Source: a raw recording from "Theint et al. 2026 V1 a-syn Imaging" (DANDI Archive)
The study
The authors inject primary visual cortex (V1) of Thy1-jRGECO1a mice with alpha-synuclein pre-formed fibrils, which seed aggregates, or a control solution, and image the awake mice through a cranial window over the following months, with or without visual stimuli.

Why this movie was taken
It is one of many recordings collected to compare neuronal activity across mice and times; it was not chosen for what it shows. Mouse 432, awake and head-fixed, faces a black screen 1 month after injection; the file does not say which injection it got. Two-photon imaging of upper-layer V1. jRGECO1a brightens when neurons and their processes fire; it does not report aggregates. Left: fluorescence. Right: rise above baseline (dF/F against each pixel's 30th percentile, black 0% to white +151%); faint flickering grain is photon noise. Pixels 1.1 µm. Clip 0 to 59.6 s, 150 frames, 0.4 s apart, each averaging 4 raw frames (10 Hz); an excerpt (raw frames 2157-2756 of 3000). Frames were rigidly aligned and smoothed; motion in depth remains and bleaching is uncorrected. The view may be rotated or mirrored.

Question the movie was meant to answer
Which neurons and processes are spontaneously active without a visual stimulus, how often, and are they active together or separately?

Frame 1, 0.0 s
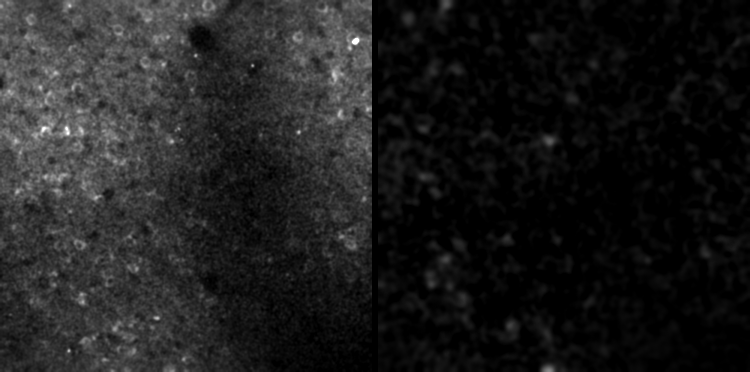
Layer 2/3 of V1 is a dense network of excitatory pyramidal cells and local interneurons, and in this Thy1 line the labelled cells are probably mostly pyramidal. When a neuron spikes, voltage-gated channels admit calcium, which binds jRGECO1a and brightens it. The signal outlasts the spikes by a few hundred milliseconds or more, so each 0.4 s frame reports recent bursts rather than single spikes. Many somata appear as rings because the indicator stays in the cytoplasm and out of the nucleus, and the haze between them is neuropil, the mesh of dendrites and axons. The dark round spot is probably a vessel in cross-section, and the broad dim band probably lies under a surface vessel that absorbs light, so its dimness does not mean silent neurons.

With only a black screen, firing must come mainly from recurrent, thalamic and arousal-related input. The recording asks whether that drive recruits cells singly or together; seeded alpha-synuclein could alter this, but the injection here is unknown.

At this moment the network is nearly quiet. A few separate, soma-sized or smaller spots rise weakly above baseline, without a shared neuropil rise. Very bright compact spots in the fluorescence show little dF/F, so brightness there reflects indicator content or steady calcium, not a current transient.

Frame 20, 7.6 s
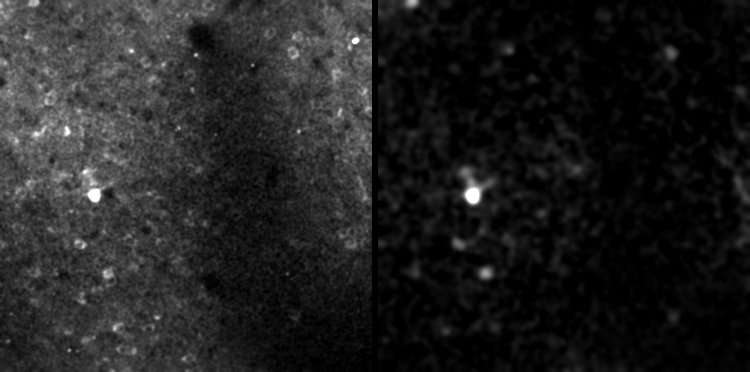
One neuron has just fired what is probably a high-frequency burst. Its soma was near baseline at 6.4 s, stirs weakly at 7.2 s and now reaches the top of the dF/F scale. Two short processes brighten with it, probably proximal dendrites where back-propagating spikes open calcium channels, although the blob at the end of one could be an adjacent cell. Tissue movement in depth is an unlikely cause, because most surrounding somata did not change. Weaker rises elsewhere, including a soma about 90 µm away that is near +90%, probably reflect fewer spikes.

The interval opened with more firing than its middle shows. At 0.4 s about eleven scattered spots and a slight neuropil rise appeared together; at 0.8 s one ring-shaped soma reached the top of the scale and faded over about a second, and two others peaked at 1.6 and 2.0 s. After near quiet at 3.2 s, several separate somata rose at 4.0 s, mostly in one part of the field, and had faded by 5.2 s. One of them was active again at 6.4 s without that group. Shared input may therefore recruit small groups loosely, while individual cells also fire separately. No neuropil rise lasts, which argues against a sustained population event so far.

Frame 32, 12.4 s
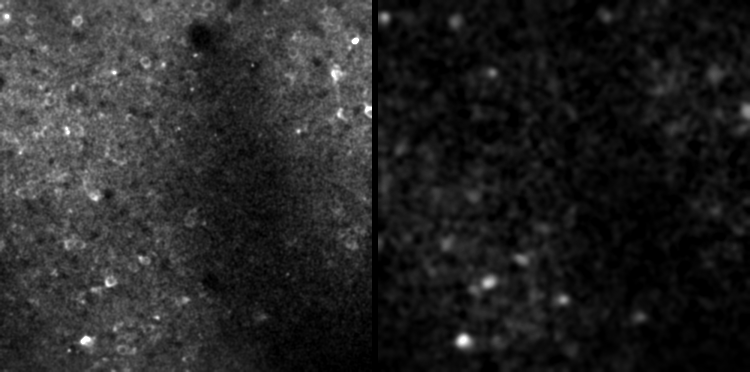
The network passes from bursts in a few cells, through a lull, to its broadest activation so far. The neuron that burst at 7.6 s is still at the top of the scale at 8.0 s, when the soma about 90 µm away reaches a similar level, so the two probably share input. The burster then loses about half its signal per frame and is near baseline by 9.2 s, as expected when spiking stops, calcium is pumped out and jRGECO1a releases what it had bound. Its processes faded sooner, probably because thin dendrites clear calcium quickly. As it decayed, other neurons peaked at 8.4 s, the strongest beside the dim band; that cell rose again, weakly, at 11.6 s. Only faint activity remained at 10.0 s.

From 12.0 s neuropil rises on both sides of the dim band, by about 6 to 9%, then 11 to 12% at 12.4 s, when about a dozen scattered somata are active together. One of the strongest was silent at 11.6 s, raised at 12.0 s and near the top now. Dendrites and axons therefore probably share input, perhaps with a brief arousal change. Most somata still do not join.

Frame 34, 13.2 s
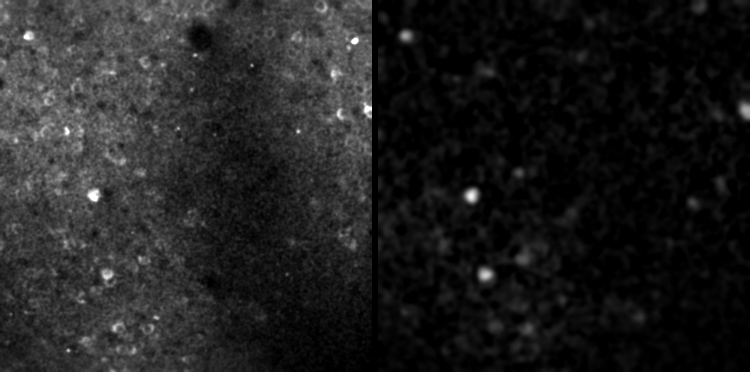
The neuron that burst at 7.6 s bursts again: its soma, partly raised at 12.4 s, goes to the top of the dF/F scale at 12.8 s, with a short process that is probably a proximal dendrite, and is already dimmer at 13.2 s. The soma stays clearly raised after its process has faded, as at 7.6 s. The soma about 90 µm away fires with it again, so the two probably receive common input.

The broader activation does not build. The neuropil rise weakens at 12.8 s, mainly across the vessel shadow, and is nearly gone by 13.2 s; the brightest cell of 12.4 s keeps about 30% of its signal after one frame. That is a normal pace: in V1 of Thy1-jRGECO1a mice, transients halved in 110 to 180 ms under anaesthesia (PMC6181368), so a quick fade alone does not imply that the tissue moved.

The distant partner is one of two touching ring-shaped somata about 9 µm apart. The farther ring led at 12.4 s and dims as the nearer one fires at 12.8 s. Both outlines lie in the same plane, so these are two neighbouring cells with different spiking, rather than one cell drifting out of focus.

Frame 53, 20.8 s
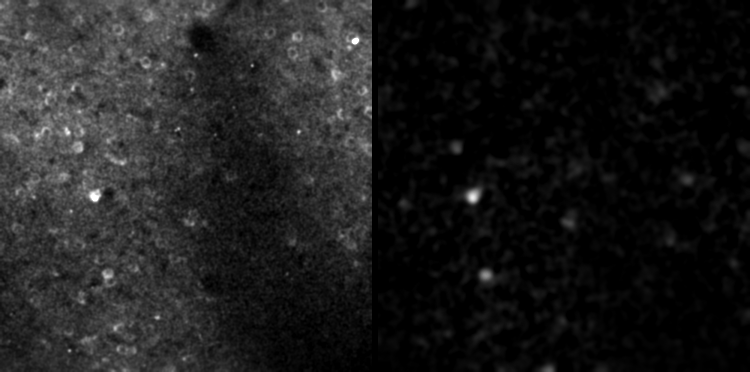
Small, changing sets of neurons carry the activity, and the two touching somata show how separately neighbours can fire. The ring nearer the burster rises with it at 13.2, 18.0 and 20.8 s. The farther ring brightens strongly at 14.4 s and stays at about twice to more than three times its baseline until 17.2 s, too long for one burst, so it probably keeps spiking, while the burster is quiet apart from a weak rise at 16.0 s. Both outlines remain visible, which favours different inputs to neighbouring cells over a shifting focal plane.

At 14.4 s about half a dozen separated somata are raised together, and most have faded by 15.6 s, while a diffuse rise covers neuropil on one side of the vessel shadow, perhaps shared input to dendrites and axons. It is gone by 16.4 s. At 17.2 s neuropil rises by about 10% on both sides of the shadow for a single frame, with about nine weak to moderate somata, a brief shared event without a dominant burst. At 19.2 to 19.6 s a different soma dominates.

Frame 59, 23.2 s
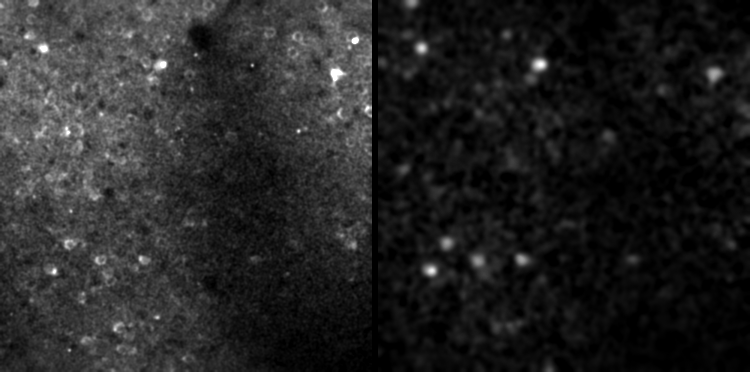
Neurons fire as two brief groups with largely different members. The recurring burster, already active at 20.8 s, reaches its peak at 21.6 s with a short, probably dendritic, process. In that same frame at least four quiet somata jump, including the burster's distant partner, and neuropil rises by about 7 to 11% on both sides of the vessel shadow. At 22.0 s a soma near the burster reaches the top of the scale, along with an elongated signal that is probably two touching somata or a soma with a process. The neuropil rise is gone by 22.4 s, so recurrent or arousal-related input probably recruited this group for under a second. The burster falls most of the way to baseline by 22.8 s, consistent with calcium clearance and indicator unbinding.

After that lull, about eight scattered somata brighten at 23.2 s, across both sides of the vessel shadow. Six rise from near baseline to more than double their resting signal in one frame, and neuropil rises again on both sides. The burster and its partner do not join, so successive shared events recruit different cells.

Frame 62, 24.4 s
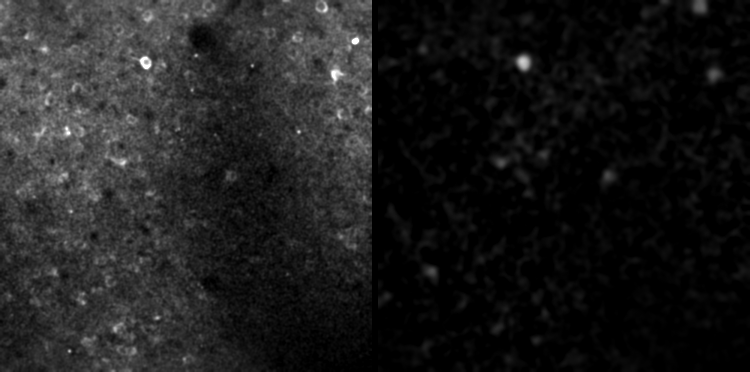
The group event at 23.2 s breaks up at different rates, and activity returns to one dominant cell. At 23.6 s about half of the raised somata have fallen to between 30 and 45% of their peaks, while four others, including a triangular, probably pyramidal cell, hold nearly their full signal before fading. Quick losses fit clearance in this line, where transients halved in 110 to 180 ms under anaesthesia (PMC6181368), and the holdouts probably kept spiking. Neuropil also fades over two frames. The joint onset is therefore probably real firing to shared input, although some contribution from depth motion cannot be excluded.

At 24.4 s a ring-shaped soma becomes very bright, about 18 µm from the strongest 23.2 s cell, so it is a neighbour. It is the cell that fired at 8.4 s, so this neuron recurs. Its cytoplasm far outshines other in-focus rings, which favours a real burst. A cell in the vessel shadow is weakly raised, showing that neurons there are detectable. Neuropil shows no shared rise at 24.4 s, so this looks like isolated firing.

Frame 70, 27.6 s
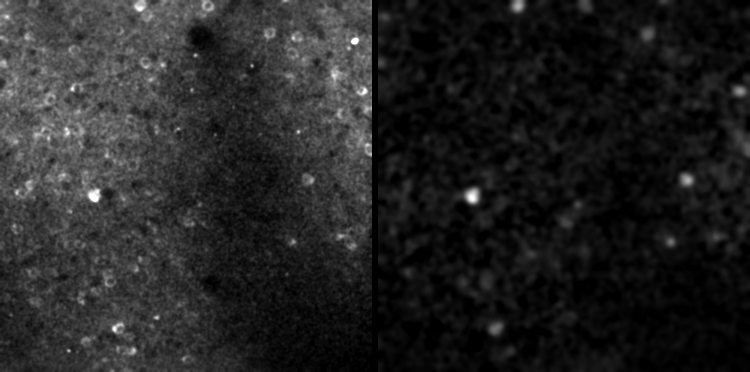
Firing passes between single neurons before a shared drive begins. The cell from 24.4 s climbs to the top of the dF/F scale by 24.8 s, is much dimmer by 25.6 s and near baseline by 26.4 s. Its ring is still visible, far dimmer, at 27.6 s, so the rise and gradual fade are probably a real burst tailing off, then calcium clearance.

Three somata at the field edge then dominate at 25.6 s; one fades by 26.0 s while the others stay bright. Separate cells lead at 26.4 and 27.2 s. At 27.6 s the burster of 7.6, 12.8 and 21.6 s reaches maximum again, after only a weak rise at 25.6 s. Its bursts thus recur at intervals of roughly 5 to 9 s, which makes it one of the most reliably active cells. This time its distant partner stays weak, so the pairing is frequent but not obligatory. One soma in the lower group brightens repeatedly, suggesting intermittent spiking.

Neuropil rises on both sides of the vessel shadow from 26.8 s and is up by about 8 to 12% at 27.6 s, when several scattered somata are also raised. Shared input or arousal could do this; depth motion or blood volume could contribute.

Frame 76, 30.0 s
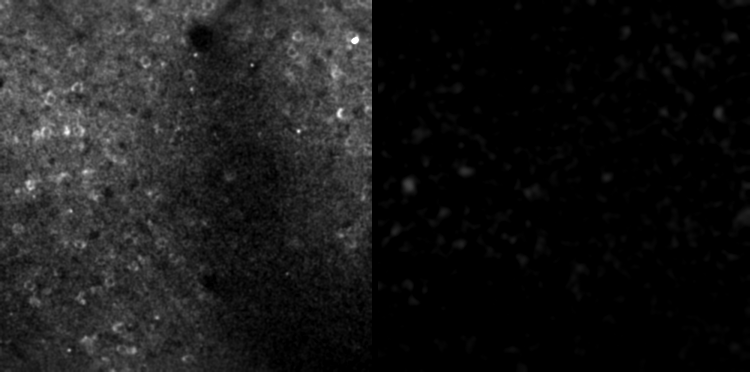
The shared drive peaks with several strong bursts, and the network then falls nearly silent. At 28.0 s about a dozen scattered spots are raised, with neuropil up on both sides of the vessel shadow. One soma toward the field edge and another nearer the shadow reach the top of the dF/F scale at 28.0 s and stay there at 28.4 s, so their bursts overlap for about half a second. At 28.8 s the edge soma keeps about a third of its signal and the other about half, as expected when spiking stops and calcium is cleared. The 27.6 s burster stays strong at 28.0 s and is near baseline by 28.8 s.

A soma across the shadow peaks at 28.8 s and fades over about 1.2 s while its ring stays in focus. At 29.2 s a neighbour of the fading burster and a cell inside the shadow brighten. The edge soma brightens again at 29.6 s, probably through renewed spiking.

The neuropil rise lasts to about 28.8 s and is gone by 30.0 s. With the dozen active somata, that persistence supports a shared drive of about two seconds in all, possibly arousal, although blood-volume changes could also shift brightness across the field.

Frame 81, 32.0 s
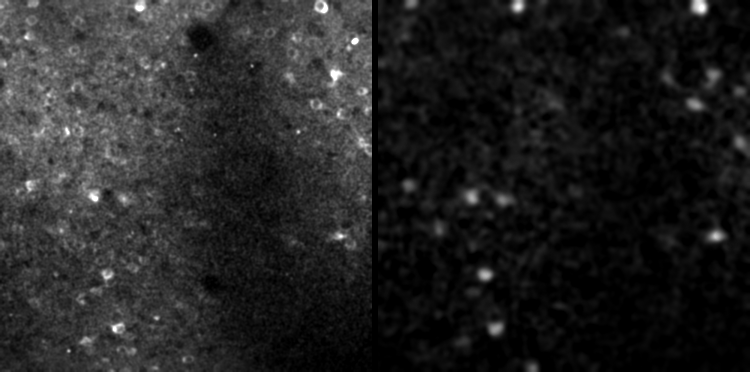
The network moves from near silence to its broadest co-activation so far, in two steps. From 30.4 to 30.8 s a few separate somata brighten, among them one near the vessel shadow. It has fallen to about a third by 31.2 s, an ordinary pace of clearance for this line, so its burst was probably short.

At 31.6 s four or five well-separated somata rise, including an angular one that is probably pyramidal. Most are still raised at 32.0 s, when about fifteen are active on both sides of the shadow, with neuropil up by 8 to 9% on both sides. The recurring burster and its partner 90 µm away are among them, firing together again. Common recurrent, thalamic or arousal-related input could recruit distant cells this way.

This event builds over two frames, several somata far outshine other in-focus rings, and the fixed pattern of outlines and dark spots around them holds steady. All three favour real firing, although a few weaker spots could still be cells moving slightly in depth.

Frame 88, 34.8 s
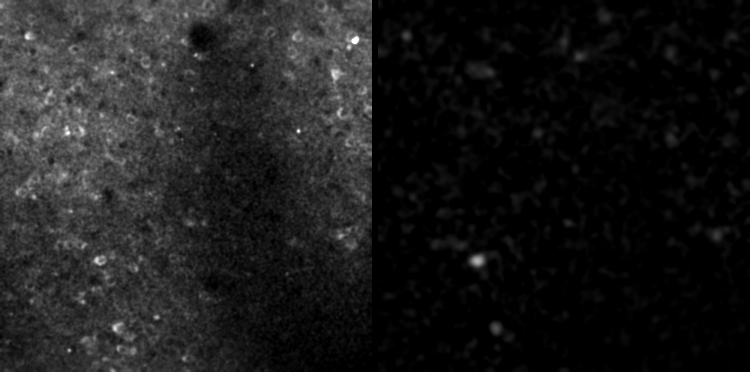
The broad co-activation breaks apart at different rates, as expected if cells stopped spiking at different times. By 32.4 s neuropil is back to baseline and most members have dropped to a quarter to a half of their signal, compatible with calcium clearance in this line (half-decay 110 to 180 ms under anaesthesia, PMC6181368). Others persist: the soma at the field edge dips and re-brightens at 33.2 s, suggesting renewed spikes, and the burster's partner stays high to 33.2 s although the burster itself fades. Another soma in the lower group stays raised, unevenly, to 34.8 s, so it probably kept spiking.

A second, weaker shared episode follows. At 34.0 to 34.4 s about ten spots are raised and neuropil rises by 8 to 11% on both sides of the vessel shadow, while a distant neuron bursts to the top of the dF/F scale. By 34.8 s the neuropil is at baseline and that neuron has lost more than half its signal. A ring-shaped soma then dominates, about 18 µm from the burster's fading partner, probably a neighbour firing after the group. Most of the network is quiet again.

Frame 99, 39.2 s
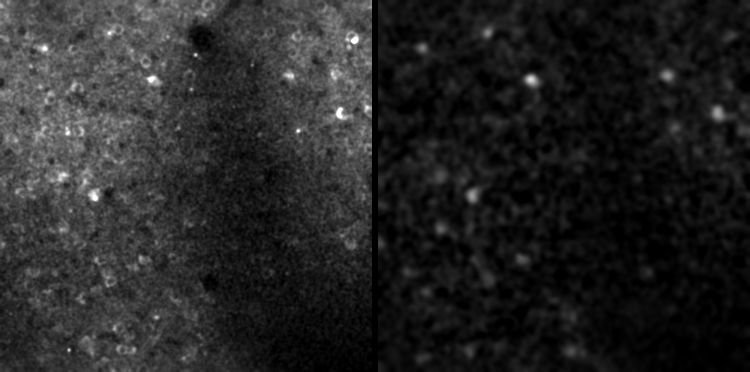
A shared drive probably reaches the network late in this interval. At 38.4 s neuropil on both sides of the vessel shadow rises faintly while one soma bursts to the top of the dF/F scale. By 39.2 s the haze persists and about eight scattered somata are raised, several strongly. Synaptic input across many dendrites and axons, perhaps with an arousal change, could bring several cells to threshold; depth motion or blood-volume change could also lift the field, and different rings are in focus.

Before this, the 34.8 s ring-shaped cell dims gradually to 35.6 s while staying in focus, supporting a real burst. Five or six separated somata then rise at 36.4 s, one at the field edge fading through 36.8 s, before near quiet at 37.6 s.

Some cells recur: the 38.4 s burster was weakly raised at 36.8 s, and two of the 39.2 s somata were raised at 36.4 and 36.8 s respectively. Membership therefore overlaps partly between episodes, rather than one fixed group firing together.

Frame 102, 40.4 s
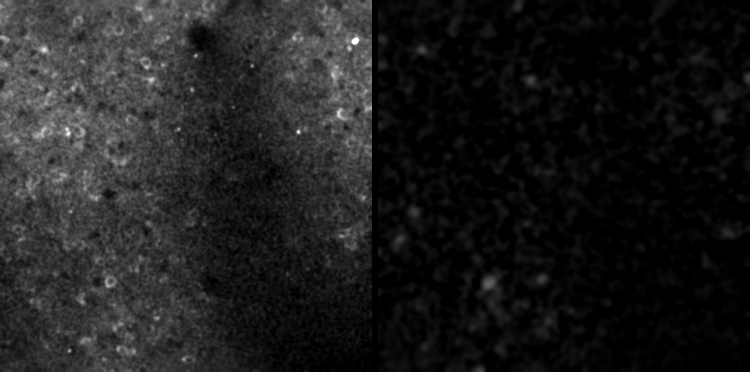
The shared episode of 39.2 s dissolves into single-cell firing and then near quiet. On the near side of the vessel shadow the neuropil rise is largely gone by 39.6 s, but across the shadow it stays at about 13% and fades only by 40.4 s. The shared drive therefore lasted one to two seconds and ended unevenly across the field. One soma beside the vessel shadow still climbs to the top of the dF/F scale at 39.6 s, probably through further spikes, then drops steeply by 40.0 s and is faint at 40.4 s.

Across the shadow, a crescent-shaped soma stays raised from 39.2 to 40.0 s, suggesting continued spiking, and dims at 40.4 s with its outline still visible. In the lower group, the farther of the two touching rings peaks at 40.0 s and fades in focus, a burst after the group episode and without its neighbour. A cell at the field edge also brightens at 40.0 s and is nearly gone one frame later.

The recurring burster, a member at 39.2 s, loses about three quarters of its signal by 39.6 s but its soma is still faintly visible. That is compatible with a short burst and normal clearance, so its membership is probably real.

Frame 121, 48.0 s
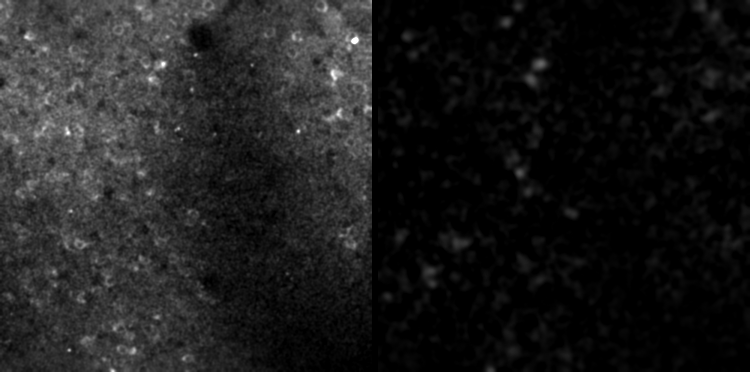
Sparse firing is interrupted by one broad episode and then returns to isolated cells. At 41.6 s a soma at the field edge brightens and neuropil rises on both sides of the vessel shadow. From 42.0 to 42.8 s about a dozen scattered somata are raised in each frame. A cell in the lower group reaches the top of the dF/F scale first, at 42.0 s, and stays strong, while a triangular, probably pyramidal cell gets there by 42.8 s. Their long activity suggests repeated spiking, perhaps under shared recurrent or arousal-related input.

The episode ends quickly: by 43.2 s only two spots remain strong, and the triangular cell's body stays in focus, dimming, as expected for calcium clearance. Two somata about 21 µm apart take turns, one at 41.6 and 44.0 s and the other at 42.4 to 42.8 s. Both were raised together at 23.6 s, so they are two neurons in one plane with different spiking.

At 46.8 s the crescent-shaped soma active around 39–40 s fires strongly again, with few partners, while neuropil rises faintly, mainly on one side. By 48.0 s it is almost at baseline. Two weakly raised neighbours near the vessel now stand out, so cells recur without a fixed ensemble.

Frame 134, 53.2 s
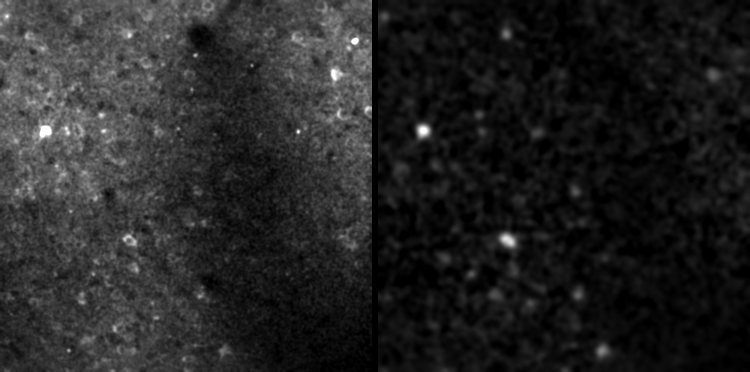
Firing again passes between small, changing sets of neurons, then a shared drive begins. After near quiet at 48.8 s, several separated somata rise by 49.6 s, among them the recurring burster, which peaks at 50.0 s. One soma beside the vessel shadow stays raised, with its ring in focus, at 50.4 s, suggesting continued spiking, while the burster fades.

By 51.6 s about ten scattered somata are active, including one inside the shadow. Two distant cells at the field edge reach the top of the dF/F scale and are dimmer but still visible at 52.4 s, consistent with real bursts followed by calcium clearance. The ring-shaped cell of 8.4 and 24.4 s fires again at 52.4 s, out of step with them.

At 53.2 s two neurons about 150 µm apart burst strongly, one of them the cell that peaked at 0.8 s, and neuropil rises by 12 to 15% on both sides of the shadow. Recurrent or arousal-related input could drive this. The set of rings in focus changes abruptly in the same frame, so the brain also moved, as it often does when an awake animal moves, and some of the sudden contrast may be a change of plane.

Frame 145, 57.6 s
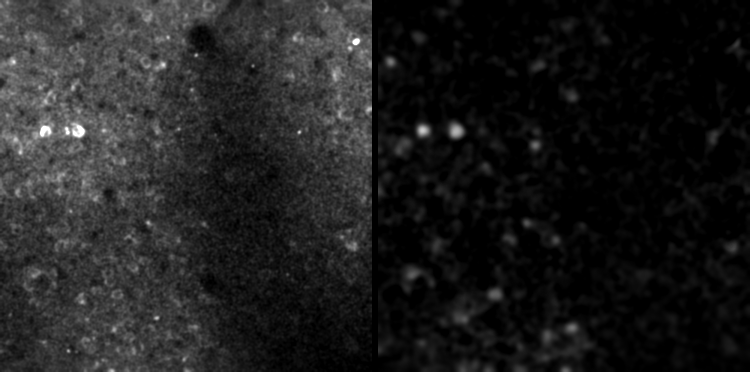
The network enters its longest and strongest shared episode of the clip. After the 53.2 s burst, neuropil stays raised, then climbs to about 18 to 23% above baseline at 55.2 s on both sides of the vessel shadow. From 54.8 to 56.4 s sixteen to eighteen scattered spots are raised in each frame, several at the top of the scale. Neuropil falls steeply by 56.8 s. Input reaching many dendrites and axons, perhaps with an arousal change, is the likely cause. The plane of focus remains different from that before 53.2 s, but neuropil returns toward baseline while the plane does not, so the shift alone poorly explains the rise.

The two 53.2 s bursters dim over about a second with their rings visible, and both jump to full brightness again at 55.2 s. One ring leaves view at 54.8 s, when the plane probably shifts briefly, but the other stays visible, so at least its second burst is secure.

That cell stays near the top of the scale to 57.2 s, probably through repeated spiking. A soma about 36 µm away, a dim ring in focus at 53.2 s, rises strongly at 56.4 s. Both are still strongly raised at 57.6 s, outlasting the neuropil event, so cell-specific input probably sustains them.

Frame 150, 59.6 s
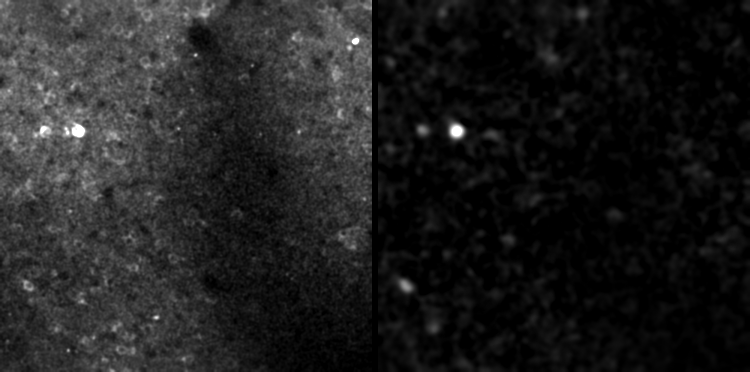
The two neighbours, about 36 µm apart, now separate, showing that nearby neurons can share an active period yet follow different spiking patterns. One brightens again by 58.0 s and stays at or near the top of the dF/F scale to 59.6 s, too long for a single burst, so it probably keeps spiking. Its 57.6 s dimming was therefore only a pause. The other holds through 58.0 s, then drops to a moderate plateau of roughly +45 to +65% from 58.4 s, probably with occasional spikes. Both remain visible, and a compact body between them stays near baseline, so depth motion poorly explains their opposite changes; cell-specific excitation or inhibition is more likely.

Elsewhere the network is quiet. The soma that burst at 0.8, 53.2 and 55.2 s rises again at 58.4 s and lingers weakly, another brightens briefly at 58.8 s, and a ring-shaped soma that was active at 56.4 s rises again at 59.6 s. Several of the closing cells are thus repeat participants. Neuropil is back at baseline from 58.0 to 59.2 s, so the clip ends with mostly separate activity after a population episode that lasted a few seconds.

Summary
Upper-layer V1 neurons, probably mostly pyramidal, receive recurrent, thalamic and arousal-related input even in front of a black screen. Bursts of spikes admit calcium, which brightens jRGECO1a; the signal usually halves within about one 0.4 s frame once spiking stops. Most neurons stayed near baseline while a few at a time fired, with near-silent gaps such as 30.0 and 40.8 s. Individual cells recurred: one soma burst at 7.6, 12.8, 21.6 and 27.6 s, with smaller events at 32.0, 39.2 and 50.0 s, often with a partner about 90 µm away. Wider episodes interrupted this. About ten to sixteen spots rose together at 12.4, 23.2, 28.0, 32.0, 34.0, 39.2, 42.0–42.8 and 51.6 s, usually with a neuropil rise on both sides of the vessel shadow, and broke up within a second or two. The longest and strongest came at 53.2–56.4 s, when neuropil rose by up to about 20% and sixteen to eighteen spots were raised from 54.8 s. The imaging plane also changed at 53.2 s. At the end two cells 36 µm apart diverged, one firing strongly while the other fell to a moderate plateau.

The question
The movie answers this largely. Of about 100 sites, nearly all somata, that rose above +70%, roughly three quarters were raised more than once within the minute and about a quarter at least five times, although 0.4 s frames cannot count spikes. In about two thirds of frames five or fewer spots stood out from the neuropil, so cells were mostly active separately. They were also loosely coordinated: neuropil on the two sides of the field rose and fell together, and more somata were active when it did. In V1, neuropil signals are known to be coherent over at least 200 µm, much more than pairs of cells (PMC5519560). Membership changed between episodes. Neighbours often fired separately, as the two touching rings did, while the burster and its distant partner repeatedly fired together. Rapid fading does not by itself indicate motion: in V1 of Thy1-jRGECO1a mice transients halved in 110 to 180 ms under anaesthesia (PMC6181368). Cells entering and leaving focus still add uncertainty, mainly from 53.2 s on, and the unknown injection prevents any conclusion about alpha-synuclein.

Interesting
1. The burster and a soma about 90 µm away fired together at 7.6–8.0, 12.8, 20.8–22.0 and 32.0 s, but not at 27.6 s. The partner's touching neighbour followed a different course, as at 14.4–17.2 s. Common input or a direct connection could explain the pairing. I am fairly sure of the pairing, not of its cause. Longer recordings, then paired patching or single-cell stimulation, could test it.

2. Shared neuropil rises accompanied the wider episodes, most strongly at 53.2–56.4 s, when the brain also moved. A movement or arousal bout could drive both, but in darkness only about a quarter of excitatory V1 cells respond to running (PMC5030095). I have moderate confidence that the rises are neural, since bright static spots did not share them, and low confidence in the cause. Pupil and locomotion tracking, with a calcium-insensitive reference fluorophore, would test it.

3. A compact, very bright body near the field edge persists from 0.0 to 59.6 s with little dF/F while surrounding cells change. It could be an unhealthy, calcium-loaded or indicator-filled cell, or indicator in lysosomes, where jRGECO1a is known to accumulate (PMC4846379). Its low dF/F is clear, although its fluorescence is at the display ceiling; its identity is a guess. A depth stack, lifetime imaging and later LAMP1 staining could identify it.

